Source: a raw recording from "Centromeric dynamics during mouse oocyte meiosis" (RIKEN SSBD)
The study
Confocal time-lapses of mouse oocytes in meiosis, on SUMO, PIAS ligases, Sgo2 and PP2A at centromeres, and on centromeric cohesion.

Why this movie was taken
It is one of several recordings of oocytes expressing a dominant-negative PIAS tethered to kinetochores through CENP-C. Here the linker is, by its name, a cleavable Rec8 fragment (Rec8 is the meiotic cohesin subunit that separase can cut); companion files use a non-cleavable version (nc). The comparison presumably tests whether releasing the tether matters; this purpose is inferred from the names. Left panel: fluorescence, maximum projection of 10 planes 2.6 µm apart; green is mNeonGreen on the fusion, magenta is H2B-mCherry (chromosomes). Right panel: transmitted light, middle plane only. 161 frames, about 5.86 min apart, 0 to 937.1 min; 0.119 µm per pixel, 30 µm field. The stage at the first frame is not recorded and no treatment time is given. Jumps of the whole field are probably re-centring. Images are smoothed, gamma 0.8, with one fixed contrast per channel, so weak green may be mostly background; bleaching is uncorrected. One frame is missing (black). The recording was not chosen for what it shows and may be uneventful.

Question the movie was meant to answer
Where and when is the green fusion visible, and how do the chromosomes behave over time in an oocyte carrying it?

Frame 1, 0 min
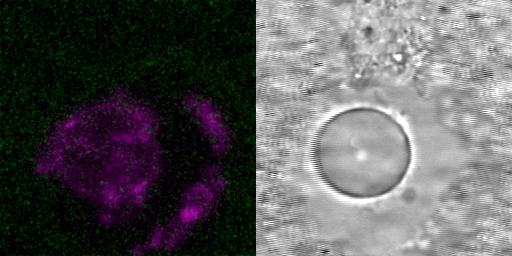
This is a fully grown mouse oocyte still in prophase I arrest, with its nucleus, the germinal vesicle, intact. In transmitted light, a smooth, organelle-free nucleoplasm surrounds a spherical nucleolus about 11 µm across, with granular cytoplasm beyond. H2B-mCherry shows chromatin wrapped around the nucleolus, with further strands away from it, probably along the nuclear periphery. The chromosomes have not yet condensed into separate bivalents. The nucleolar wrapping resembles the surrounded-nucleolus state, which in other work marks oocytes competent to resume meiosis.

On resumption, Cdk1 normally drives nuclear envelope breakdown, and bivalents condense and align on a spindle. Hours later, APC/C activates separase, which cuts Rec8 along the arms so homologues part. Sgo2–PP2A protects centromeric Rec8, holding sister chromatids together until meiosis II.

The fusion should bring dominant-negative PIAS to kinetochores through CENP-C, disturbing local SUMO ligation, and its Rec8 linker should let separase release it at anaphase I. No kinetochore-like mNeonGreen foci are visible. The faint signal is scattered speckle, somewhat sparser over the nucleus, consistent with background or cytoplasmic autofluorescence, perhaps with a little unbound fusion. The protein may still be too scarce to detect, or not yet concentrated at centromeres.

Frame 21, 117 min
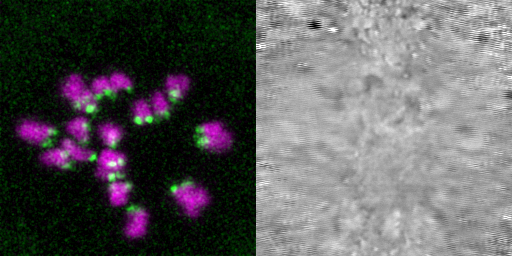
The oocyte has resumed meiosis and entered prometaphase I. The nucleolus and smooth nucleoplasm are still intact at 53 min but gone by 59 min, so germinal vesicle breakdown falls between. The chromatin contracts around the lost nucleolus's site, then by 100–117 min resolves into compact bodies, probably bivalents, some overlapping in projection. This fits Cdk1-driven condensation.

The mNeonGreen fusion is still undetectable at 59 min, forms its first foci by 64 min, about 5–10 min after breakdown, and brightens steeply until about 80–95 min. These foci mark chromosome ends, where mouse centromeres lie, as expected for CENP-C targeting. Such a rapid onset suggests that nuclear breakdown let cytoplasmic fusion reach kinetochores, or that Cdk1 raised CENP-C's affinity; newly accumulated protein could contribute.

Many foci face the cluster's interior, with arms outward. In other mouse oocytes, early microtubules arrange chromosomes this way around a nascent spindle; microtubules are unlabelled here. No metaphase plate has formed, and the fusion's persistence fits separase still being inactive.

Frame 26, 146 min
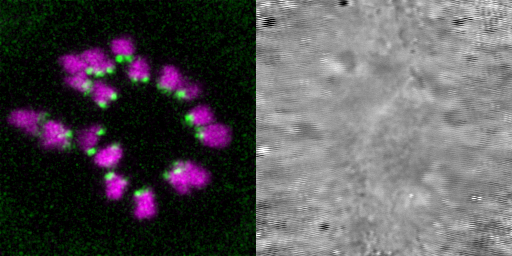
The oocyte is organizing its bivalents into a ring, resembling the "prometaphase belt" described in other mouse oocytes. At 117 min several bivalents cut across the cluster's interior. They shift outward gradually, and by 141–146 min a chromosome-free space roughly 8–12 µm wide lies inside an irregular ring, with a few bodies still stacked outside it. Because the projection spans several planes, the empty centre favours a belt viewed along its axis over a complete spherical shell.

The likely cause is a growing, unlabelled microtubule ball: chromosome arms are pushed outward, probably by chromokinesins, while kinetochores stay near its surface. In line with this, most CENP-C-targeted mNeonGreen foci face inward, often as pairs at one end of a bivalent. These pairs probably mark the two homologues' centromeres, not yet pulled toward opposite poles.

The bound fusion has not visibly blocked this rearrangement, though there is no control here. Its foci persist without clear loss, and no homologues separate, as expected before anaphase I.

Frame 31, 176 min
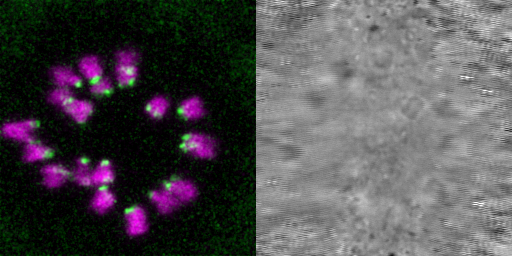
The oocyte remains in prometaphase I, and its belt is opening and spreading rather than collapsing into a metaphase plate. Two bivalents that bulged into the chromosome-free space shift to its edge, and by 176 min the outer stacked group has fanned into a single-file arc continuous with the ring. The cavity is now roughly 14–15 µm across at its widest. About 18 bodies can be counted, close to the 20 bivalents expected with some overlap, so none appears to have split into homologues.

The likely driver is still an enlarging microtubule ball that carries bivalents along its surface, although slow rotation of the belt could also alter its projected outline.

CENP-C-targeted mNeonGreen foci stay bright and mostly face inward, often as close pairs. Homologous centromeres are therefore not visibly stretched toward opposite poles, suggesting that stable biorientation has not been achieved; in other mouse oocytes this takes hours. Retention of the fusion gives no sign of separase cleavage.

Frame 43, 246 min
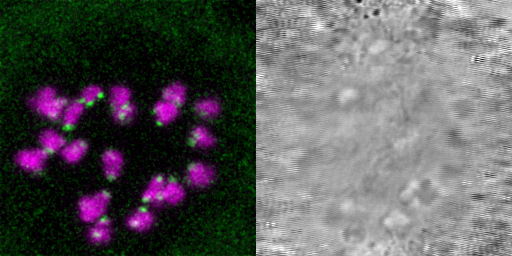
The oocyte remains in prometaphase I, its bivalents still mobile and without a metaphase plate. The belt stops widening: it becomes rounder and more evenly spaced by about 223 min, then shortens along one axis from roughly 20 to 18 µm by 246 min. This could be an early change in the shape of the unlabelled microtubule ball, but tilting of the belt would look similar.

Individual bivalents keep repositioning. One leaves the belt's flank, lingers inside the ring from about 182 to 234 min, then rejoins a neighbouring stretch of the belt, while another enters from the opposite edge. In this projection they are probably sliding over the ball's surface rather than crossing its interior, as in other mouse oocytes, where bivalents travel over a spherical spindle toward the rim of the future equator [PMC12457643]. About 19 bodies are resolvable at 223 min, still consistent with 20 intact bivalents.

CENP-C-targeted mNeonGreen foci still sit mostly at inward ends, but the brightest have faded by about a quarter since 176 min, while H2B-mCherry holds steady. Bleaching, coarse sampling in depth or gradual loss of fusion could explain this; separase cleavage is unlikely while the homologues remain joined. Consistent stretching of homologous centromeres toward opposite poles is still not evident.

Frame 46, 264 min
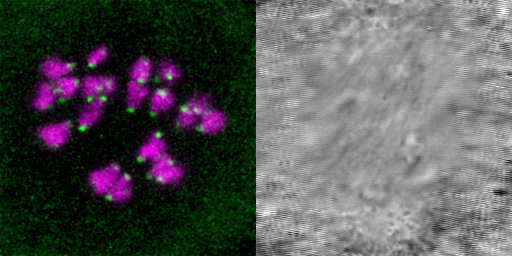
The oocyte is still in prometaphase I, but several bivalents now look stretched, possibly the first attempts at biorientation. The slender bivalent near the crowded side of the belt stays elongated from 246 to 264 min, with CENP-C-targeted mNeonGreen at both ends about 4 µm apart. Another across the cavity carries foci roughly 3.5 µm apart by 264 min, and a few neighbours carry foci at opposing ends. They lie along similar axes, parallel to faint striations in the organelle-poor region, perhaps spindle fibres of an elongating microtubule ball. In other mouse oocytes, Kif11-driven elongation of the spherical spindle stretches bivalents in this way [PMC12457643]. Many other bivalents still have inward or closely paired foci, so stretching is not yet general; overlap in projection could also mimic it.

The belt becomes less regular without clearly shrinking along its length. The bivalent inside the cavity moves to the crowded side, leaving a wide gap beside the small group opposite. About 18 bodies remain countable, with no homologue separation. The fusion neither fades further nor recovers between 246 and 264 min.

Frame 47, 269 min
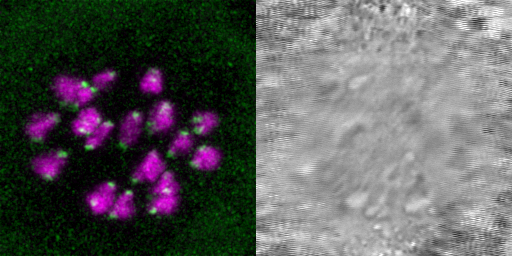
The oocyte now looks further into biorientation: homologous kinetochores of many bivalents are being drawn apart along a shared axis. At least six bivalents carry CENP-C-targeted mNeonGreen at opposite ends, about 3–4 µm apart. These include the slender bivalent, a newly isolated one beside it, others along the belt's nearer flank and one or two in the group across the cavity. Their axes run roughly parallel to each other and to the faint fibre-like striations, which favours a bipolar spindle over chance overlap.

Alignment is still lacking. Bivalents spread over roughly 18 µm along that axis, while crowded groups loosen and several edge into the cavity. Biorientation is therefore preceding congression to a plate. About 18 bodies remain, and the fusion persists at their kinetochores, consistent with intact arm cohesion resisting the pull and separase remaining inactive.

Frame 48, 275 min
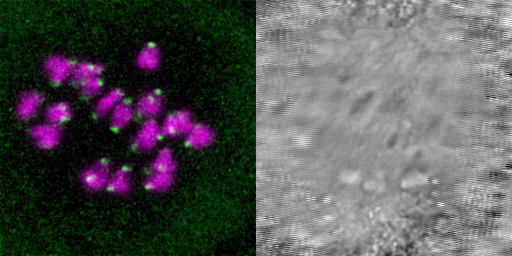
The oocyte appears to be starting congression: bioriented bivalents near the middle of the cluster are gathering into a loose row. After allowing for a shift of the whole field, the slender bivalent moves about 2 µm inward to lie beside the isolated one, while two further along approach the same line from opposite sides, each by 1–1.5 µm. The row runs roughly perpendicular to the axis linking their CENP-C-targeted mNeonGreen foci, as a forming metaphase plate should. Opposing kinetochore pulls, adjusted by chromokinesins and plus-end motors, are the probable cause.

Congression is only partial. One bivalent stays isolated on one side and a lower group on the other, so the spread along the axis remains about 15 µm. Yet several of the lower bivalents already carry foci at opposite ends, so biorientation does not by itself bring immediate alignment. Overlap now limits counting to about 16–18 bodies. The fusion persists and no homologues separate.

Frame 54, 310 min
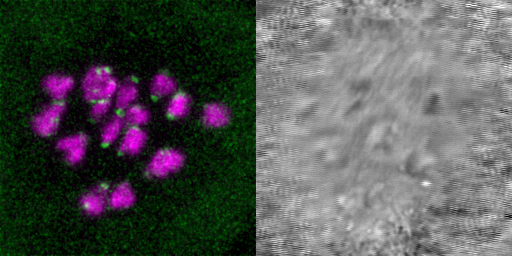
The oocyte is still in prometaphase I, with bivalents trading places along the spindle axis instead of settling at a plate. The once-isolated bivalent lengthens with mNeonGreen foci at both ends by 299 min, then, allowing for field shift, moves 3–4 µm into the crowded group by 305 min. Stretching before this quick move suggests both homologous kinetochores had been captured. The two overlapping bivalents on the opposite flank also approach the middle more gradually.

The slender bivalent does the reverse: it leaves the row at 281 min by about 4 µm, lingers out to 293 min, then returns by 310 min, still elongated with foci at its ends. The row I took for the start of a plate was therefore provisional. Unequal or renewed microtubule attachments probably cause such excursions.

Spread along the axis stays near 15 µm because two bivalents remain well outside. The fusion persists at many kinetochores and no homologues part, consistent with inactive separase.

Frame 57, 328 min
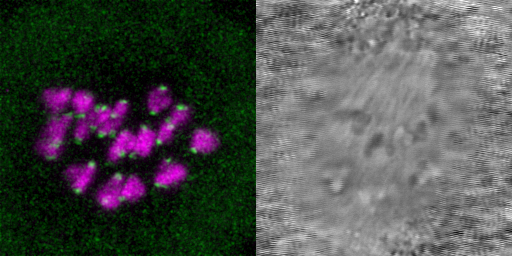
The oocyte is biorienting more of its bivalents and drawing them toward the spindle equator, though it remains in prometaphase I. CENP-C-targeted mNeonGreen now marks opposite ends of peripheral bivalents where such pairing was unclear at 310 min; in the lower group, two carry foci about 3–3.5 µm apart. The overlapping stack on the other flank resolves into a side-by-side row, with foci along both edges, as expected when homologous kinetochores face opposite poles. Their axes match increasingly distinct spindle-like striations.

Bivalent centres spread over about 12 µm along that axis by 328 min, down from about 16 µm, probably reflecting balanced kinetochore pulls and chromokinesin pushing. Spindle rotation could contribute, and tilt could make a partial plate look wider.

A gap still separates the lower group from the rest, so no plate has formed. The fusion persists and about 18 bodies were resolvable at 322 min, with no homologues parting: arm cohesion is apparently holding.

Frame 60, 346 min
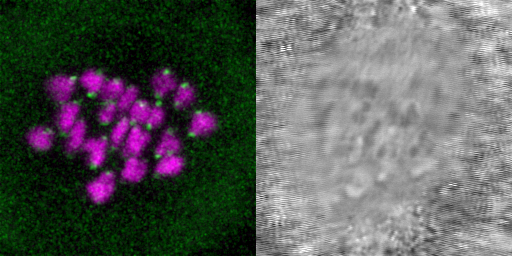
The oocyte's bivalents loosen slightly from the compaction gained by 328 min, so congression is still incomplete and partly reversible in prometaphase I. The larger group is tightest at 334 min, when its bivalents crowd into a band. By 340–346 min this band loosens: bivalents occupy the gap above the lower group and one sits apart on the flank, although the overall spread of the set grows by only 1–2 µm. The gathering of 334 min was therefore temporary, but most of the earlier narrowing is kept.

With less overlap, about 20 bodies can be counted at 346 min, matching the full set of intact bivalents. Newly resolved neighbours are thus probably whole bivalents moving apart, not separating homologues.

CENP-C-targeted mNeonGreen persists, often at opposite ends, so many bivalents look bioriented yet unaligned. Unstable or unequal microtubule attachments could explain this. Spindle tilt could also spread the projected array, and would fit the fainter striations at 346 min.

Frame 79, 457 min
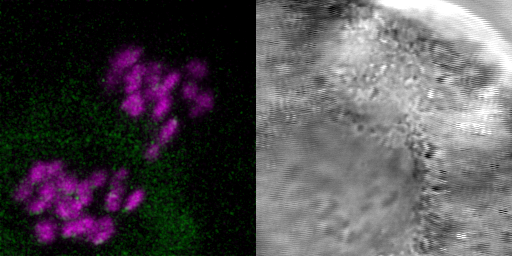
The oocyte has entered anaphase I: at 445 min its bivalents still form one mass, by 451 min the homologues are parting into two sets, and by 457 min the sets lie about 16 µm apart along the spindle axis. Bivalents still strayed toward one pole at 363–398 min, then rejoined the main mass by 422–439 min. At 445 min they remained a loose, oblique array, so anaphase began without a visible tight plate, although spindle tilt could hide one.

Between 445 and 451 min, APC/C probably activated separase, which cut arm Rec8 and ended the tug-of-war. One set lies nearer the cortex, as needed for polar-body formation, but I cannot identify a completed polar body. Two bodies trail behind the cortical set, probably lagging chromosomes.

The CENP-C-targeted mNeonGreen foci had already faded to about half their early-prometaphase brightness, yet they drop faster as homologues part: by about a quarter at 451 min and by half at 457 min, leaving a few faint specks. H2B-mCherry also dims, by about a quarter. In two companion oocytes carrying the non-cleavable fusion the foci stay clear on the parting chromosomes, which supports separase cutting the Rec8 linker here; falling Cdk1 activity could still add to the loss. The fusion has not prevented homologue separation.

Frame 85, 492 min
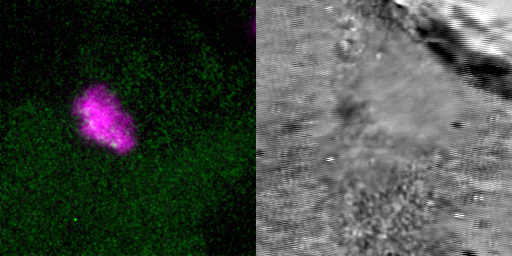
The oocyte has moved from anaphase I to a probable telophase I, its retained chromosomes packing into one compact mass. Through 469 min this set is still a loose cluster of individual chromosomes about 13 µm wide. The chromosomes merge from 474 min, the last straggler joins by 480–486 min, and at 492 min the mass is about 9 by 5 µm. Falling Cdk1 activity and end-on gathering at the spindle pole probably drive this; the stronger H2B-mCherry largely reflects closer packing.

The sister set leaves the view toward the cortex, reappearing as a trace at the field edge at least 20 µm away, so the spindle has probably elongated. The mass lies across fine striations in the organelle-poor zone, probably the midzone. The two trailing bodies still accompany the cortical set at 463 min; no chromatin remains in the visible gap afterwards. A cortical fold appears from 474 min, perhaps the polar-body furrow.

CENP-C-targeted mNeonGreen stays reduced to sparse, weak specks, consistent with lasting release, though incomplete cleavage or rebinding remains possible.

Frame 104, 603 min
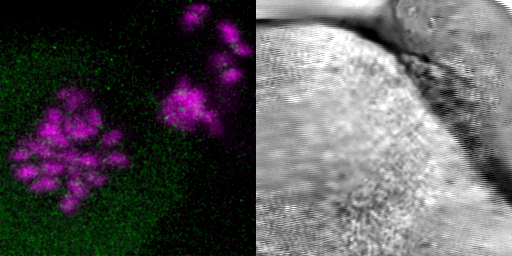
The oocyte has left telophase I and appears to be in prometaphase II. Its retained chromosomes stay packed until about 527 min, begin to emerge at 551 min, then separate by 568 min and spread across about 14–15 µm by 603 min. No nucleus re-forms and the chromosomes stay condensed, as expected in mouse oocytes, where Cdk1 activity rebounds without interphase. A reorganizing, unlabelled spindle probably drives the dispersal.

Roughly 17–20 bodies are resolvable, closer to 20 sister-chromatid pairs than 40 single chromatids. Centromeric cohesion is therefore probably still largely intact, although overlap could hide some premature separation.

By 586–603 min, a separate cell beside the oocyte looks like the first polar body. Its apparent chromatin includes a compact cluster near the boundary and several scattered bodies.

Weak CENP-C-targeted mNeonGreen spots are clearer within the packed mass at 510–527 min, then remain faint and sparse. Some fusion may have escaped cleavage or rebound, or packing may have concentrated it; metaphase I levels do not return.

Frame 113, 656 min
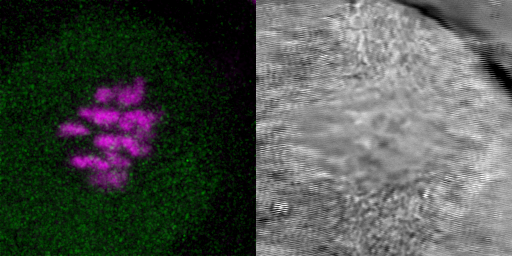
The oocyte's prometaphase II chromosomes are gathering toward the equator of a now recognizable spindle. A lens-shaped, organelle-poor zone with fine striations, about 20 µm long by 656 min, encloses them. From 633 min many lengthen along the striations and form rows. Their spread along that axis falls from about 14 µm at 603–621 min to 11 µm at 644 min, then slips back to about 12 µm as one juts poleward.

Balanced sister-kinetochore pulls could explain this. Individual chromosomes stray at 621 and 633 min, then rejoin, so congression is incomplete but reversible. About 15–17 bodies are resolvable, some overlapping, which favours joined sister pairs over 40 freed chromatids. Widespread cohesion loss would probably scatter them more.

No bright mNeonGreen foci return, so sister orientation is unmarked. The faint haze fills the oocyte but not the space outside it, and had already risen during prometaphase I, so unbound, newly made fusion is a likelier source than camera background; fusion released at anaphase may add to it, and a shallower imaging depth could exaggerate the rise. The first polar body's chromatin stays as a cluster plus scattered bodies until 638 min, then leaves view, probably through re-centring.

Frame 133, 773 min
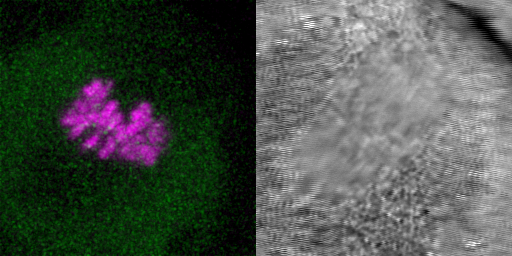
The oocyte is turning its meiosis II spindle and gathering its chromosomes into a rough metaphase plate. The organelle-poor zone, its striations and the chromosome long axes swing together by about 40°, mostly between 674 and 715 min, while the nearby cortex keeps its orientation. One pole now points toward that cortex. Actin-driven cytoplasmic flow may be turning the spindle, although mature metaphase II spindles in other mouse oocytes usually lie parallel to the surface.

Congression comes mainly after the rotation. Chromosomes spread about 12 µm along the spindle axis at 674 min; one still juts poleward at 732 min, but by 756–773 min most form an oblique, notched band about 8–9 µm wide. Balanced kinetochore pulls probably explain this, and some 16–18 bodies at 732 min still favour joined sister pairs. Premature loss of centromeric cohesion would be expected to prevent such a gathering.

No sisters separate. Only weak mNeonGreen specks overlie the chromosomes, barely above background, so metaphase I levels of bound fusion have not been restored.

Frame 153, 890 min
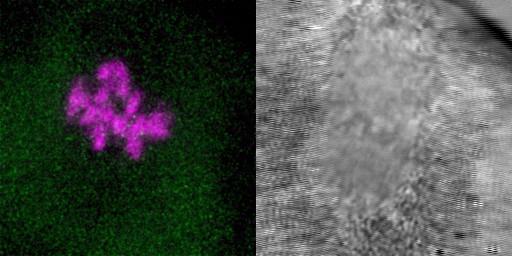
The oocyte remains in meiosis II without anaphase, holding a rough plate from which individual chromosomes keep escaping. Most stay in a band about 7–8 µm deep. It loosens slightly at 832–861 min, when one juts toward the inner pole, and tightens again by 873–884 min although a chromosome still protrudes there. At 890 min an arch bulges toward the other pole and two chromosomes project inward, spreading the set over about 11 µm along the spindle axis. These are local excursions; the plate as a whole is not lost.

The organelle-poor zone gradually swings another 30–40°, leaving its axis oblique to the cortex rather than pointing at it. From 873 min the chromosome band lags 10–25° behind, so it lies askew to the spindle. Unstable sister-kinetochore attachments could underlie the excursions; spindle tilt could exaggerate them. Without a control, neither the fusion nor imaging stress can be blamed.

No two sets part, as expected if APC/C is restrained, and the still-clustered bodies argue against widespread cohesion loss, although overlap now prevents a reliable count. The few mNeonGreen specks among the chromosomes are barely above background; metaphase I levels do not return.

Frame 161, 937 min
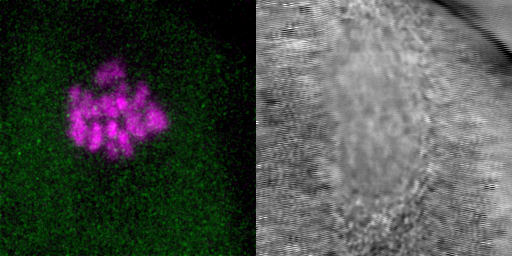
The oocyte ends the recording in meiosis II without anaphase, about eight hours after its homologues parted, its chromosomes still shifting along the spindle. The arch toward the outer pole has largely sunk into the mass by 896–908 min. One chromosome then juts about 3 µm toward the inner pole at 914 min and is back by 937 min, when another body stands apart on the outer side. The rest form a band about 8–9 µm deep, slightly looser than before but now lying more squarely across the organelle-poor zone, so the chromosomes appear to be catching up with the earlier spindle rotation.

These reversals suggest sister kinetochores repeatedly losing and regaining balanced attachment. Emi2 normally restrains APC/C at this stage. Overlap prevents a count, but recoverable congression still favours joined sisters.

mNeonGreen appears only as isolated, transient specks, some off the chromosomes. The fusion was thus clearly kinetochore-bound only from 64 min to anaphase I, consistent with separase release but not proving it.

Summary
Mouse oocytes resume meiosis when Cdk1 breaks down the nuclear envelope and condenses bivalents. Kinetochores then capture spindle microtubules, and separase ends meiosis I by cutting arm Rec8. Here the nucleus breaks down between 53 and 59 min, and mNeonGreen first marks kinetochores at 64 min. Bivalents form a belt by 141–146 min, probably around a microtubule ball. From about 264–269 min many stretch between opposite-facing kinetochores, but congression repeatedly reverses and no tight plate was seen.

Homologues part between 445 and 451 min, about 6.5 h after nuclear breakdown, probably after APC/C activates separase; the foci drop sharply over 451–457 min. Retained chromosomes are compact by 492 min, and a first polar body is evident by 586–603 min. Chromosomes disperse again by 603 min without forming a nucleus, and gather into a rough plate by 773 min as the spindle turns; single chromosomes then keep escaping from it. The oocyte remains in meiosis II at 937 min, probably restrained by Emi2, with no visible sister separation.

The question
The movie answers the descriptive question largely, but the mechanism only partly. The fusion is undetectable at 0 and 59 min, kinetochore-bound from 64 to 445 min, weaker at 451 min and reduced to sparse specks at 457 min. Its foci had already faded by about half between 94 and 439 min, while a diffuse signal built up in the oocyte. Weak spots reappear in the packed chromatin at 510–533 min, but bright foci never return through 937 min. Chromosomes biorient, congress unstably, separate at anaphase I, and regather in meiosis II.

The sharp fall fits separase release. Two companion oocytes with the cleavable fusion also lose most of their focal signal within the first two anaphase frames, whereas two with the non-cleavable version keep clear foci on parting or freshly packed chromosomes. This supports cleavage, but those foci also become weak in meiosis II, so the later absence has other causes too, and reduced CENP-C binding as Cdk1 falls may contribute. Without uninjected or wild-type PIAS controls, effects of dominant-negative PIAS on alignment or cohesion cannot be judged; individual sisters are not resolved.

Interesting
1. Anaphase I begins from a loose, oblique array (445 min), with two bodies trailing the cortical set at 457 min. The oocyte spindle checkpoint responds only weakly to a few misaligned chromosomes [PMC3898714], so it may tolerate this. A companion oocyte with the same fusion formed a tighter plate, so the fusion does not always prevent one. The trailing is fairly certain; the absence of a plate is less so, given spindle tilt. Mad2 and microtubule imaging, with uninjected and wild-type PIAS controls, would test this.

2. The polar body contains a compact chromatin cluster plus scattered bodies (603 min). The trailing chromosomes may have stayed separate, or polar-body chromatin may be fragmenting. The scatter is clear, its cause uncertain. Tracking kinetochores with a non-cleavable CENP-C label, then chromosome spreads, would distinguish these.

3. In meiosis II the spindle turns by about 40° (mostly 674–715 min), then another 30–40° by 890 min, when the chromosome band lags behind it. In arrested eggs the spindle is normally kept parallel to the cortex [PMC8448345]. Rotation may disturb attachments, or weak attachments may arise independently. I am moderately sure of the rotation, and unsure of any causal link. Labelled tubulin and kinetochores, with acute actin inhibition, would test it.

